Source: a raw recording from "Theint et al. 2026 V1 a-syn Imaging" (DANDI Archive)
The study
The authors inject primary visual cortex (V1) of Thy1-jRGECO1a mice with alpha-synuclein pre-formed fibrils, which seed aggregates like those in Lewy body dementias, or a control solution. They image the awake mice through a cranial window over the following months and ask how the pathology affects spontaneous and visually evoked activity.

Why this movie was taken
One of many recordings, not chosen for its content. Mouse 973, awake and head-fixed, 4 months after injection; fibrils or control is not stated. Two-photon imaging of upper-layer V1. jRGECO1a, a red calcium indicator, brightens in neurons and their processes when they fire; it does not report aggregates. Left: fluorescence. Right: same field, rise above each pixel's 30th percentile in this clip, black 0% to white +60%, smoothed; faint flickering grain is photon noise. By protocol, gratings in one of 8 directions appear to the opposite eye for 1 s, then 3 s of gray screen; onsets and directions are not in the file. Clip 0 to 59.6 s, 150 frames 0.4 s apart, each averaging 4 raw frames (10 Hz), so fast events are blurred. Pixels 1.1 µm. Frames were rigidly aligned; motion in depth and bleaching are uncorrected.

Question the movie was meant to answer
Which cells or areas change in brightness while gratings are shown, when, and how often?

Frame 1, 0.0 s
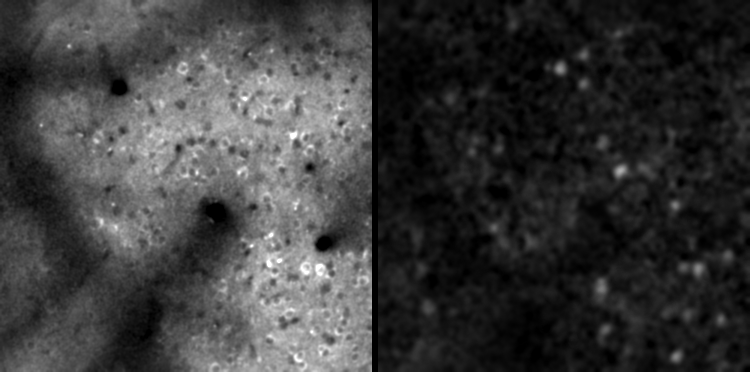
Excitatory neurons of upper-layer V1 fill this field, embedded in a glowing neuropil of dendrites and axons that also carry jRGECO1a. Many somata appear as rings because the indicator is concentrated in the cytoplasm and weak in the nucleus. The small dark discs are probably unlabelled cells or capillaries in cross-section; the larger black holes are probably penetrating vessels, and the broad dark bands are probably shadows of vessels at the surface.

When a neuron spikes, calcium enters through voltage-gated channels, binds the indicator and brightens it, and the signal outlasts the spikes by hundreds of milliseconds. In healthy mouse V1, each neuron prefers certain grating directions and neighbours' preferences are intermixed, so a grating should recruit a scattered subset, on top of spontaneous and arousal-linked firing. The experiment asks whether alpha-synuclein pathology alters that balance; this mouse's treatment is not stated.

Activity is now sparse. A dozen or so scattered, soma-sized spots sit modestly above their own baseline, including a few in the cell-rich region beside the vessels, while the neuropil stays near its floor. No population-wide event is under way. The bright rings in the raw image need not be firing, since resting brightness also reflects expression level. Without stimulus times, these spots could be visual responses, spontaneous firing or decaying earlier transients.

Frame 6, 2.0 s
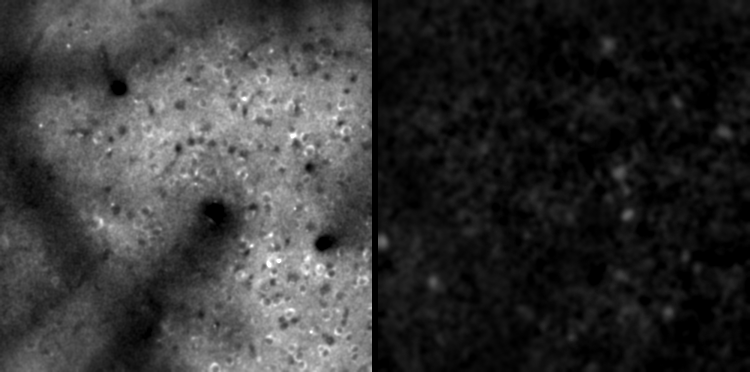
V1 stays in a sparse, asynchronous regime: a few neurons brighten and fade while others take over, and no shared burst appears. A cell in the upper left lights up by 0.4 s and fades over about a second, and another nearer the field centre peaks at 0.8 s and is almost gone by 1.2 s. These time courses fit brief spiking followed by calcium clearance and indicator unbinding.

By 1.6 s a different small group is active, including two neighbouring neurons right of centre and one near the top, and all three remain faintly raised now. The upper cell of that pair was also active at 0 s and dim in between, so it has probably fired again.

The whole background dips at 1.6 s and recovers within one frame, more like movement in depth than neuropil silencing. The few cells rising around then could be a weak grating response, but spontaneous firing would look the same.

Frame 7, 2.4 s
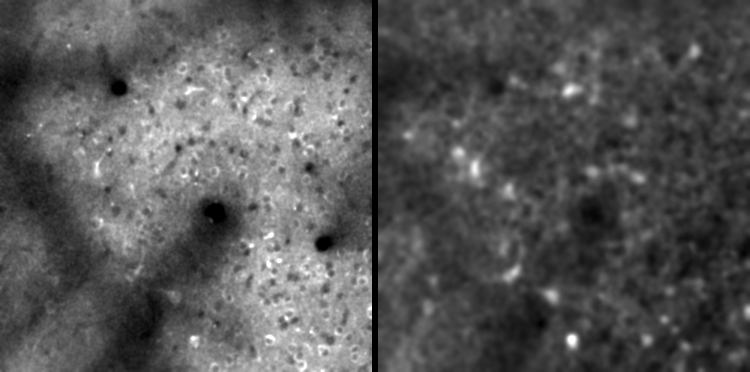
The imaging plane has probably shifted slightly within the cortex, so this abrupt, field-wide rise cannot be read simply as V1 firing together. In one frame the field brightens by roughly 14% relative to its mean, more strongly in proportion on the left than in the cell-rich lower right, and a new set of scattered bright spots appears. In the raw fluorescence some structures change too: thin, branching processes, probably dendrites or obliquely cut cells, appear at upper left, near the top and beside the lower vessel shadow, and some rings gain or lose contrast. The vessels, the dark streak above the upper-left vessel and most dark discs stay, so any shift is small. Calcium entry could also light up a dim process, so real dendritic and neuropil activity may be mixed in.

The two neighbours right of centre have not switched off: they are still about 25% above baseline, but the raised neuropil now hides them. The mouse may have moved, and in other mouse V1 studies running and arousal also raise activity. Whether the same anatomy returns will help separate the two.

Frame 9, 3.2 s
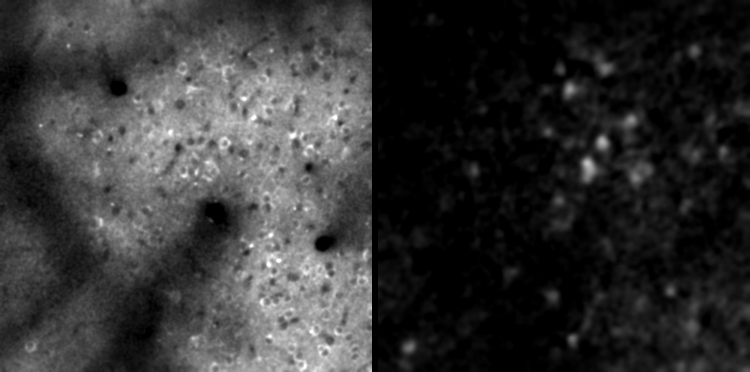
The field-wide rise ends as abruptly as it began, yet that alone does not separate movement from activity. The neuropil stays lifted through 2.8 s, then falls to near its floor within one frame, most completely on the left. In other Thy1-jRGECO1a mice the somatic signal halves in about 0.11 to 0.18 s [PMC6181368], so calcium clearance could produce a fall this fast. The branched processes behave differently: those at upper left and near the top dim only in part and still stand out now, which suggests either a slower drift of the plane or dendrites whose calcium clears later.

A modest cluster of neurons now stands above baseline, mostly above and to the right of the central vessel, where a tight group of rings also sharpens in the raw image. The brightest two, near 40%, are new and are not the neighbours seen at 1.6 s; one was already raised at 2.8 s and the other rises only now. Some may be firing, and a grating response is possible, but refocusing alone could produce this cluster. Their next few frames should help: a short spike burst should be gone within a frame or two, whereas a focus change may persist.

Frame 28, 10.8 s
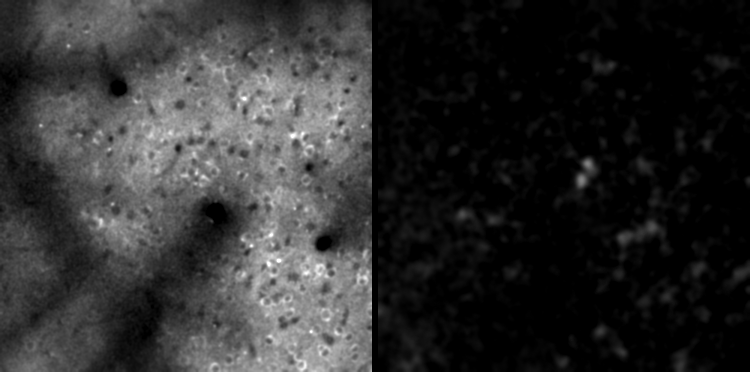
V1 returns to sparse, rotating activity, with strong single cells and two diffuse rises. The 3.2 s cluster is almost gone by 4.4 s. That fits calcium clearance, but the group of rings above the central vessel also blurs, so the test I proposed is not decisive.

A cell beside the lower vessel shadow reaches about 50% at 4.4 to 4.8 s and stays raised to 6.0 s. The neuropil climbs gradually from 4.4 s and peaks at 5.6 s, when one upper-left neuron and one or two below the right-hand vessel brighten. The landmarks stay in place, so real synaptic and axonal activity, driven by a grating or arousal, is more plausible here than at 2.4 s.

At 6.8 s a neuron to the left of the central vessel jumps to about 53% and is back at baseline by 7.6 s, a clear brief burst. Fine structure shifts slightly in this same frame, towards its 2.8 s arrangement, although the broad rise does not recur. Activity is lowest from 7.6 to 8.8 s.

At 9.6 s one neuron from the 3.2 s cluster brightens again, followed at 10.0 s by three along the top. A second diffuse rise at 10.4 s lasts one frame. Now a pair above the central vessel stands out over silent neuropil, and fine structure has shifted again, about 4 s after 6.8 s.

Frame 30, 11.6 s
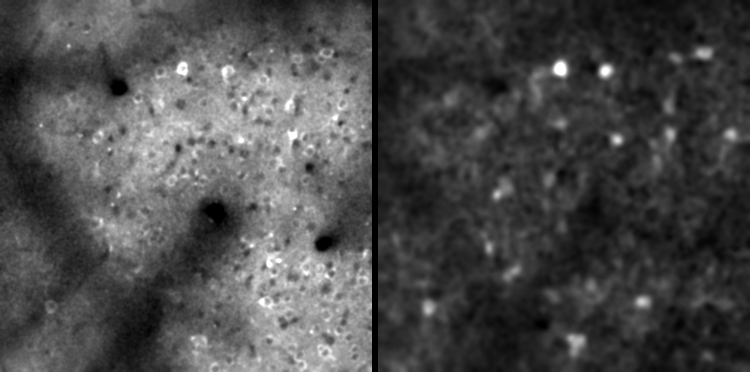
V1 moves from near silence into its strongest single-cell firing so far, with a broad neuropil rise. At 11.2 s one neuron near the top jumps from baseline to the +60% limit while nearby rings and vessels stay in place, so a burst of spikes loading its soma with calcium is the best reading. It is just as bright now; because jRGECO1a in this kind of mouse halves in under 0.2 s [PMC6181368], it has probably gone on firing. A neuron below and to the right of the central vessel also brightens at 11.2 s and fades only partly.

By 11.6 s a second strong neuron has appeared to the left of the first, with a faint curved trail beside it that may be its dendrite. The neuropil rises further, but the ring group above the central vessel blurs and new rings sharpen at upper right. The plane is returning from its 10.8 s position, so the later recruits are less secure. Of the earlier pair, one cell is near baseline by 11.2 s and the other by now.

The broad rises at 2.4, 5.6, 10.4 and 11.6 s do not keep one spacing. The small shifts of fine structure do: they come at about 2.8, 6.8 and 10.8 s, one per 4 s trial. Grating-triggered movement could drive those shifts, with visual or arousal-linked firing on top.

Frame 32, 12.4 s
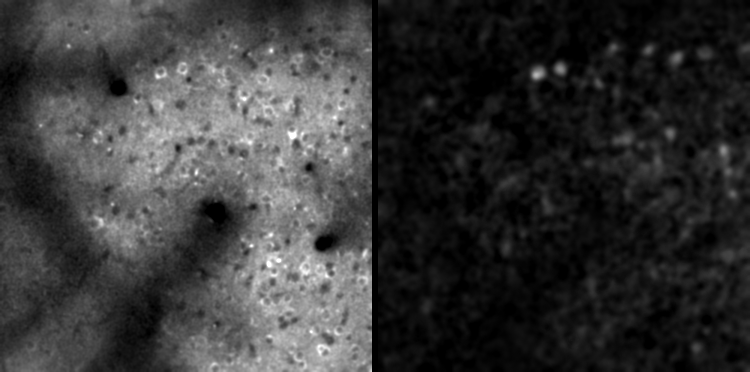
V1's broad activation collapses within 0.8 s. The neuropil eases at 12.0 s and is close to its floor now, while most scattered recruits disappear. Fine structure changes little across these frames, so the end of firing and calcium clearance explain this better than another shift in depth.

The first strong neuron near the top drops from the limit to about 22% at 12.0 s and 6% now. That speed is what clearance predicts for this indicator once spiking stops. The second holds through 12.0 s, then falls to about half, with its ring still visible, so it probably stopped firing one frame later. Its left-hand neighbour is already raised at 11.6 s and holds near 36%, now slightly brighter than the second cell, which suggests continued firing. The trail I called the second cell's dendrite overlaps this neighbour and may belong to it instead.

A spot left of the lower vessel shadow lasts one frame, too brief to assign. Small rises remaining along the upper right could be spiking or refocusing.

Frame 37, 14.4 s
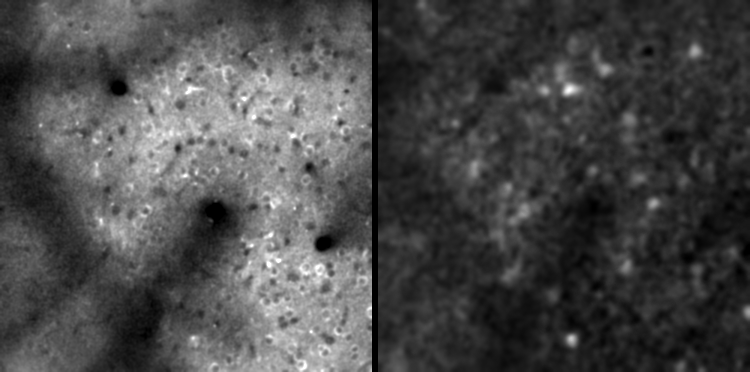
V1 winds down to near silence by 14.0 s, then shows another abrupt, diffuse rise that probably mixes cortical movement with activity. Of the pair near the top, the right-hand neuron is faint by 12.8 to 13.2 s, while its left neighbour stays bright until 13.2 s, dims at 13.6 s and is gone at 14.0 s. Both outlast the indicator's own decay, so their spiking probably dwindled rather than stopping at once. One neuron farther right along the top and another above the central vessel brighten at 13.2 to 13.6 s and then vanish, consistent with brief firing.

At 14.4 s the neuropil lifts in one frame, proportionally more on the left. A branched process reappears at upper left and another near the top, and some rings change, much as at 2.4 s, while the dark streak above the upper-left vessel stays. Fine structure has now shifted at about 2.4, 6.8, 10.4 and 14.4 s, once per 4 s trial, which fits a small movement on every trial. The strong neuropil rise and the bright processes came on only the first and last of these, so calcium in dendrites and neuropil may add to the shift. The bright upper-left spots still cannot be called spiking.

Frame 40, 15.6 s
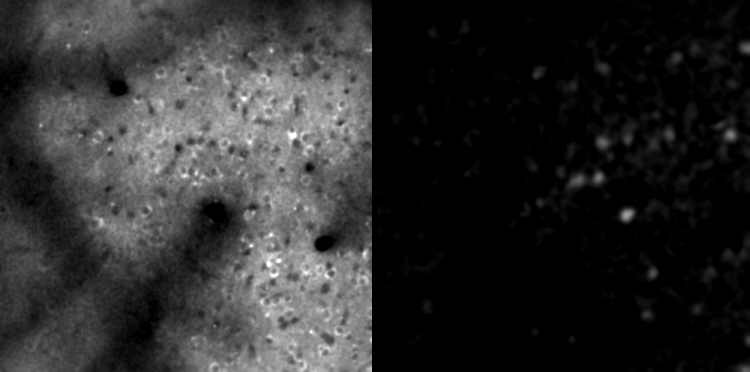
V1's diffuse rise ends within one frame, as at 3.2 s. The neuropil stays lifted through 15.2 s and then falls to its floor, a speed that calcium clearance in this mouse type allows, so the fall alone does not show movement. The branched process at upper left weakens from 14.4 s and has largely gone by now, and the one near the top fades more slowly, so the plane probably also drifted back over about a second.

Individual cells turn over during that drift. The bright upper-left spots fade by 15.2 s as a ring above them sharpens, consistent with changing focus. The neuron left of the central vessel that burst at 6.8 s is raised to about 35% from 14.4 to 15.2 s and vanishes with the neuropil, so its loss is ambiguous.

Just above that vessel, one neuron jumps to 50% at 15.2 s and is down to 18% now, a plausible brief burst, though nearby rings also sharpen. The brightest cell now, to the vessel's right, is new: spiking or refocusing could explain it.

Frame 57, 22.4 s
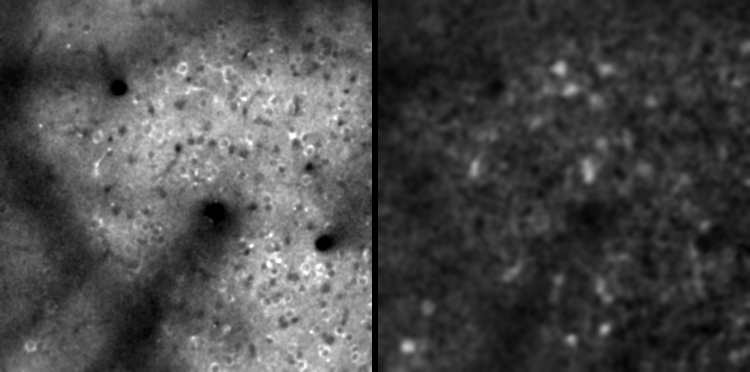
V1 passes through quiet spells broken by single-cell bursts, then another diffuse rise with the earlier shifted anatomy. The 15.6 s cells have faded by 16.8 s; a few cells at far right and above the vessels flare at 17.2 s, and little is active at 18.0 s. At 18.4 to 18.8 s fine structure shifts again with a modest neuropil lift.

At 19.2 s a neuron near the top jumps from baseline to the +60% limit and its soma far outshines its neighbours, which favours a spike burst; it is at 39% at 19.6 s and nearly gone by 20.0 s, as clearing calcium predicts. It is the neuron that burst at 11.2 s, 8.0 s earlier, so a repeated grating response is plausible. A neuron left of and below the central vessel reaches about 53% at 20.8 s during another brief lift.

An upper-left neuron is raised from 19.2 to 21.2 s, but its ring then gives way to its right-hand neighbour's, a handover refocusing could produce. Now, after a field-wide trough at 21.6 to 22.0 s, the neuropil lifts and the upper-left process returns, as at 2.4 and 14.4 s. Those gaps are 12.0 and 8.0 s, and weaker shifts fall between them at 4 s steps, so some movement is probably locked to the trials. Visual drive may ride on it.

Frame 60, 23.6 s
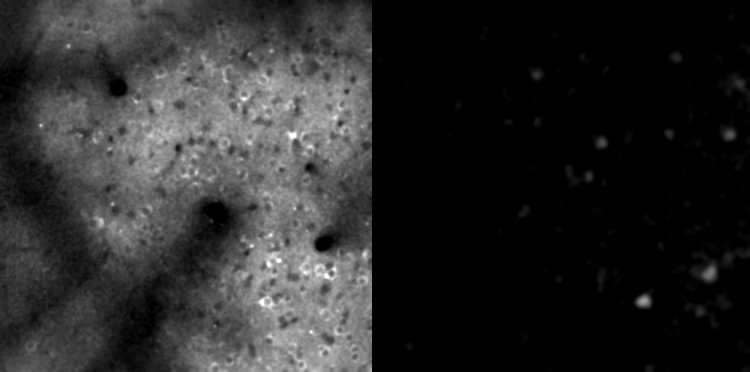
V1's diffuse rise ends in steps as the cortex probably drifts back to its usual depth, while one neuron gives a cleaner sign of firing. The neuropil stays lifted at 22.8 s, eases at 23.2 s and reaches its floor now. The upper-left process fades away by 23.2 s, before the neuropil finishes falling, much as after 14.4 s.

Above the central vessel, a neuron only faintly raised at 22.4 s brightens sharply at 22.8 s, holds at 23.2 s and is now dim. Its ring brightens while the neuropil and the upper-left process change little, so a short spike burst is the best reading. Its final drop coincides with the shift, so defocus may have hastened it.

The lower-left neuron stays bright through 23.2 s, then disappears as its ring weakens, a loss focus could explain. Two cells below the right-hand vessel now stand out; the lower one's ring brightens abruptly, so it may have just fired, though refocusing remains possible.

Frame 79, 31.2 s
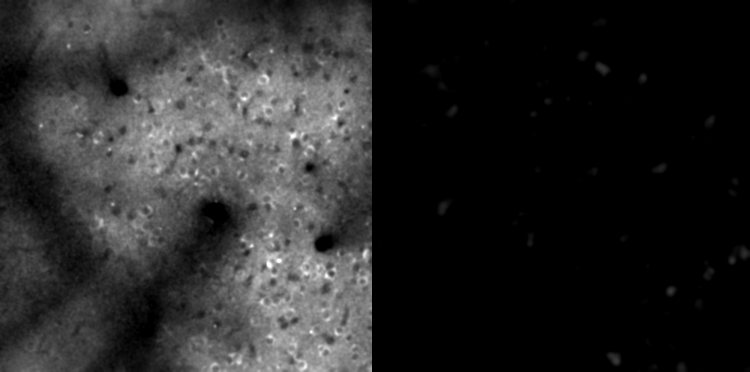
Two sets of V1 neurons alternate with the trial rhythm. Cells spaced along the top and one above the central vessel are bright around 24.8 s, are lost by 26.0 s, and brighten together again at 28.4 to 28.8 s, 4.0 s later. This matches the trial period, so repeated drive from gratings is plausible. However, the top rings appear and vanish with them in the raw image, and fine structure is in the same arrangement both times, so return to one depth could reveal the same set. The leftmost top cell was already raised at 24.0 s, and a lower-left neuron joins only the first time, so recruitment is not identical.

Between the two, the neuron left of the central vessel gives a strong burst: about 48% at 26.4 s, 58% at 26.8 s and 42% at 27.2 s, alone over quiet neuropil. It did the same at 6.8 s, 20 s earlier, and was nearly absent at 2.4 and 22.4 s although the anatomy shifted then too, so refocusing alone does not explain it. Direction-selective firing could.

The lower of the 23.6 s pair peaks at 24.0 s and is faint by 24.8 s, as calcium clearance predicts. A neuron at the lower edge flares to 58% for one frame at 30.8 s, during a weak left-sided neuropil rise. All is at its floor now, while a branched process near the top suggests another depth shift.

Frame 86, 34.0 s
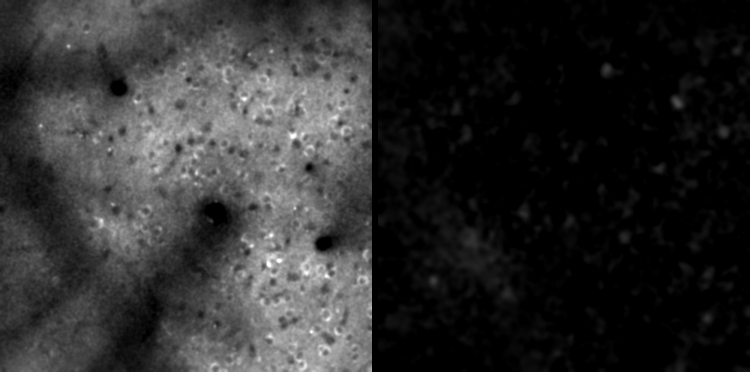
V1 goes through another brief recruitment and returns to near silence. A few lower-right neurons brighten at 31.6 s and are mostly lost by 32.0 s. Firing peaks at 32.4 to 32.8 s over near-silent neuropil. One neuron just above the central vessel jumps from baseline to about 50% in both frames, is at 13% by 33.2 s and gone by 33.6 s, as expected of a short spike burst followed by calcium clearance. A neuron near the top rises at 32.0 s, peaks near 49% at 32.4 s, and falls to 29% and then 8%, another good candidate for spiking. At 32.8 s a third cell brightens to the central vessel's lower left.

This peak follows those near 24.8 and 28.8 s at about 4 s spacing, modestly strengthening the case for grating drive, though the participants are only partly alike and the depth cycle repeats too.

At 33.6 s neuropil reaches its floor while one lower-left neuron stands out for a single frame, too briefly to assign. Now a weak diffuse rise beside the lower-left vessel shadow could be local neuropil activity or a slight shift of that shadow.

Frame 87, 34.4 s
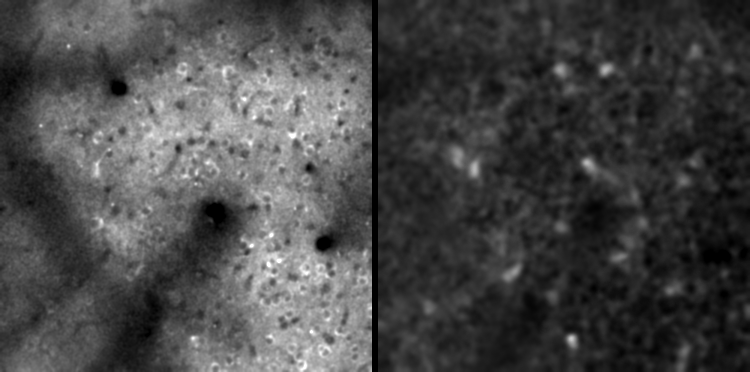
V1 shows another abrupt, field-wide neuropil rise, and the branched processes of 2.4, 14.4 and 22.4 s return with it, so a similar small shift of the cortex has probably recurred. Within one frame the thin process at upper left reappears, along with one beside the lower vessel shadow, while vessels, the dark streak above the upper-left vessel and most dark discs stay. The paired upper-left spots and the curved spot by that shadow lie on these structures, so they may be refocused anatomy, dendritic calcium or both.

The right-hand neuron of a pair near the top is the better candidate for spiking: it was already slightly raised at 34.0 s and is near 37% now, with its ring in place. It is the cell that burst at 11.2 and 19.2 s. Its left-hand neighbour's ring appears only now, so refocusing could explain it. An elongated spot above the central vessel trails a faint tail, perhaps a dendrite.

The gaps between these four events are about 12, 8 and 12 s, all multiples of the 4 s trial, and smaller shifts fill most of the intervening trials. Trial-locked movement is therefore likely, but the strong neuropil rise comes on only some trials, so stimulus-dependent firing or variable arousal may set its size.

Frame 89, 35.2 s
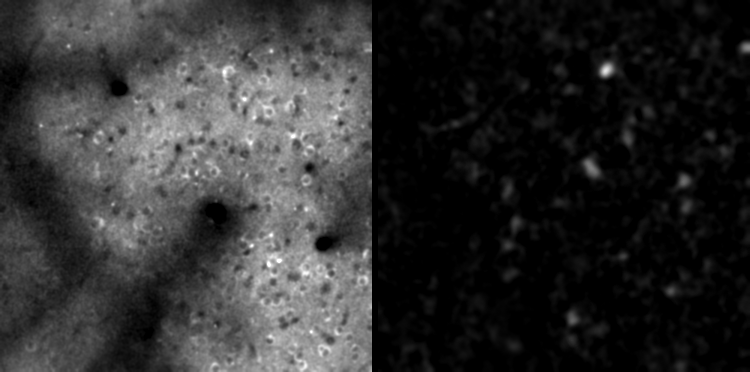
V1's diffuse rise ends as after 14.4 and 22.4 s, while one neuron remains active through the change. The neuropil stays lifted at 34.8 s and falls to its floor by now. The upper-left process is almost as strong at 34.8 s as before, then weakens clearly by now without quite disappearing, so calcium is clearing, the plane is drifting back, or both.

The right-hand neuron of the pair near the top rises to about 52% at 34.8 s and stays near 47% over silent neuropil. Its ring remains in view throughout, and the signal outlasts the indicator's decay several times over, which supports repeated spiking. Its left-hand neighbour dims at 34.8 s and is near baseline now while its ring is still faintly visible, so fading calcium may explain it as well as refocusing.

The elongated spot above the central vessel also persists, but its tail fades at 34.8 s, either a process leaving the plane or calcium clearing. A lower-right neuron is brightest at 34.8 s and gone now, too brief to assign. The faint thin line now at upper left could be a neurite or a capillary's shadow moving away.

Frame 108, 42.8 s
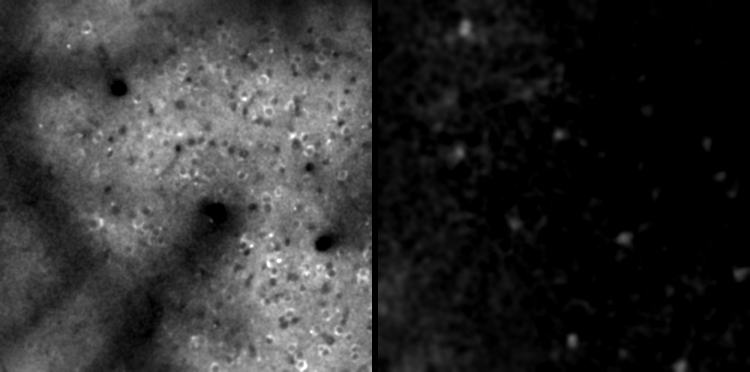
V1 alternates between near silence and strong single-cell bursts, without a large population event. The top neuron of 35.2 s peaks at 35.6 s, reaching the +60% limit over floor-level neuropil, and falls to 27% and then 12% by 36.4 s, as calcium clearance predicts. A lower-left neuron is raised from 36.4 to 37.2 s and still faintly so at 37.6 s, after the neuropil has fallen to its floor, which suggests its own firing. The neuron left of the central vessel returns at 38.4 to 38.8 s, near 30%, 12 s after its previous burst.

At 39.6 s a neuron above and left of the central vessel rises from near baseline to about 50% while the neuropil is silent, then drops to 31% and 8%, one of the cleanest bursts here. At 41.2 to 41.6 s neurons near the top brighten with one below the right-hand vessel. The right-hand top cell is the neuron that was bright at 35.6 s, but its ring also returns, so refocusing remains possible.

At 42.4 s two far upper-left cells and one nearer the centre brighten sharply, to about 40 to 55%, with a weak left-sided neuropil rise; the topmost is still raised now. The branched upper-left process is only faint, so the strong 34.4 s event is not repeated, although fine structure again shifts near 38.8 and 42.8 s.

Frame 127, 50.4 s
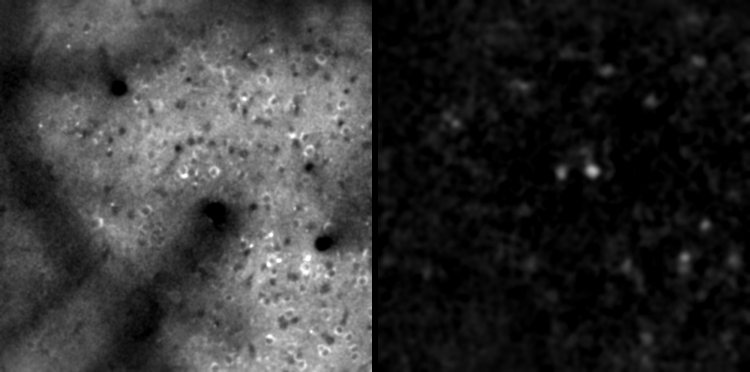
V1 moves through weak firing, a broad rise, a field-wide trough and then new recruitment of neighbouring neurons. At 44.0 to 44.4 s one neuron near the top reaches about 50% and another above the central vessel about 39%, with a slight neuropil lift at 44.4 s; both have faded by 45.2 s, compatible with brief firing.

At 46.4 s neuropil lifts across the field and the paired upper-left spots and branched process return, 12.0 s after the 34.4 s event. This adds to the case for a shift recurring at trial multiples, with a rise weaker than at 34.4 s. At 48.0 s almost everything, active cells included, falls below baseline. Such uniform dimming suggests movement more than silencing.

By 49.2 s a neuron above the central vessel and one below the right-hand vessel outshine their neighbours. At 49.6 s a cell to the right of the first flares to about 58%, and it fades to 40% and 15%, a likely spike burst. The neuron below the right-hand vessel dips at 49.6 s and recovers at 50.0 s, so it has probably fired again, and the first neuron's signal lasts well beyond the indicator's decay, implying continued firing. Now a ring beside the faded burst stands out as well, and because it has also sharpened, refocusing may contribute.

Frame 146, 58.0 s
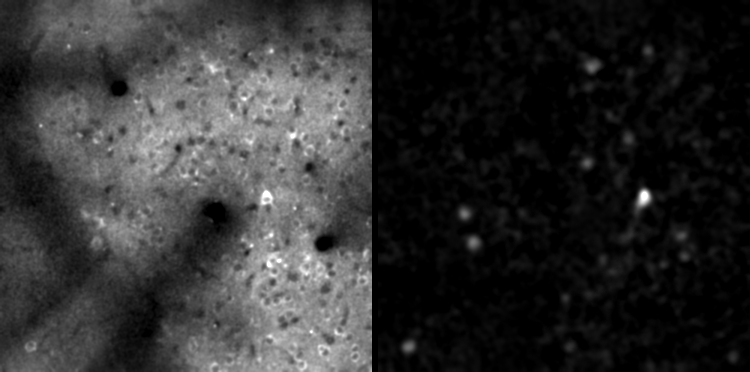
V1 cycles through small recruitments, a diffuse rise and a trough, then produces one of its strongest single-cell signals. At 50.8 s the pair above the central vessel gives way to the neuron left of that vessel, at about 45% for a single frame and 12 s after its last appearance. By 51.6 s three neurons along the top are bright, up to about 50%. They are dimmer at 52.8 s, as dwindling firing and clearing calcium predict, while a lower-right corner cell flares.

At 54.4 s neuropil lifts, proportionally more on the left, 8.0 s after the last broad rise, and the upper-left process returns, so the shifted arrangement of 46.4 s recurs. A neuron near the top and one below the central vessel reach about 45 to 55% and stay bright at 54.8 s, which suggests firing, though focus may help. By 55.6 s nearly everything falls below baseline, probably through movement. One neuron just above the central vessel still stands out at 45%, which favours spiking, and is gone by 56.0 s.

A neuron right of that vessel climbs from baseline at 56.8 s to 46% at 57.2 s and reaches the +60% limit at 57.6 s. It is still there now, its whole soma bright with a faint trailing process, probably a dendrite. It far outshines its neighbours, so a sustained spike burst is likely. The lower-left cell's ring has been visible only since 57.2 s, so that weaker signal may be refocusing.

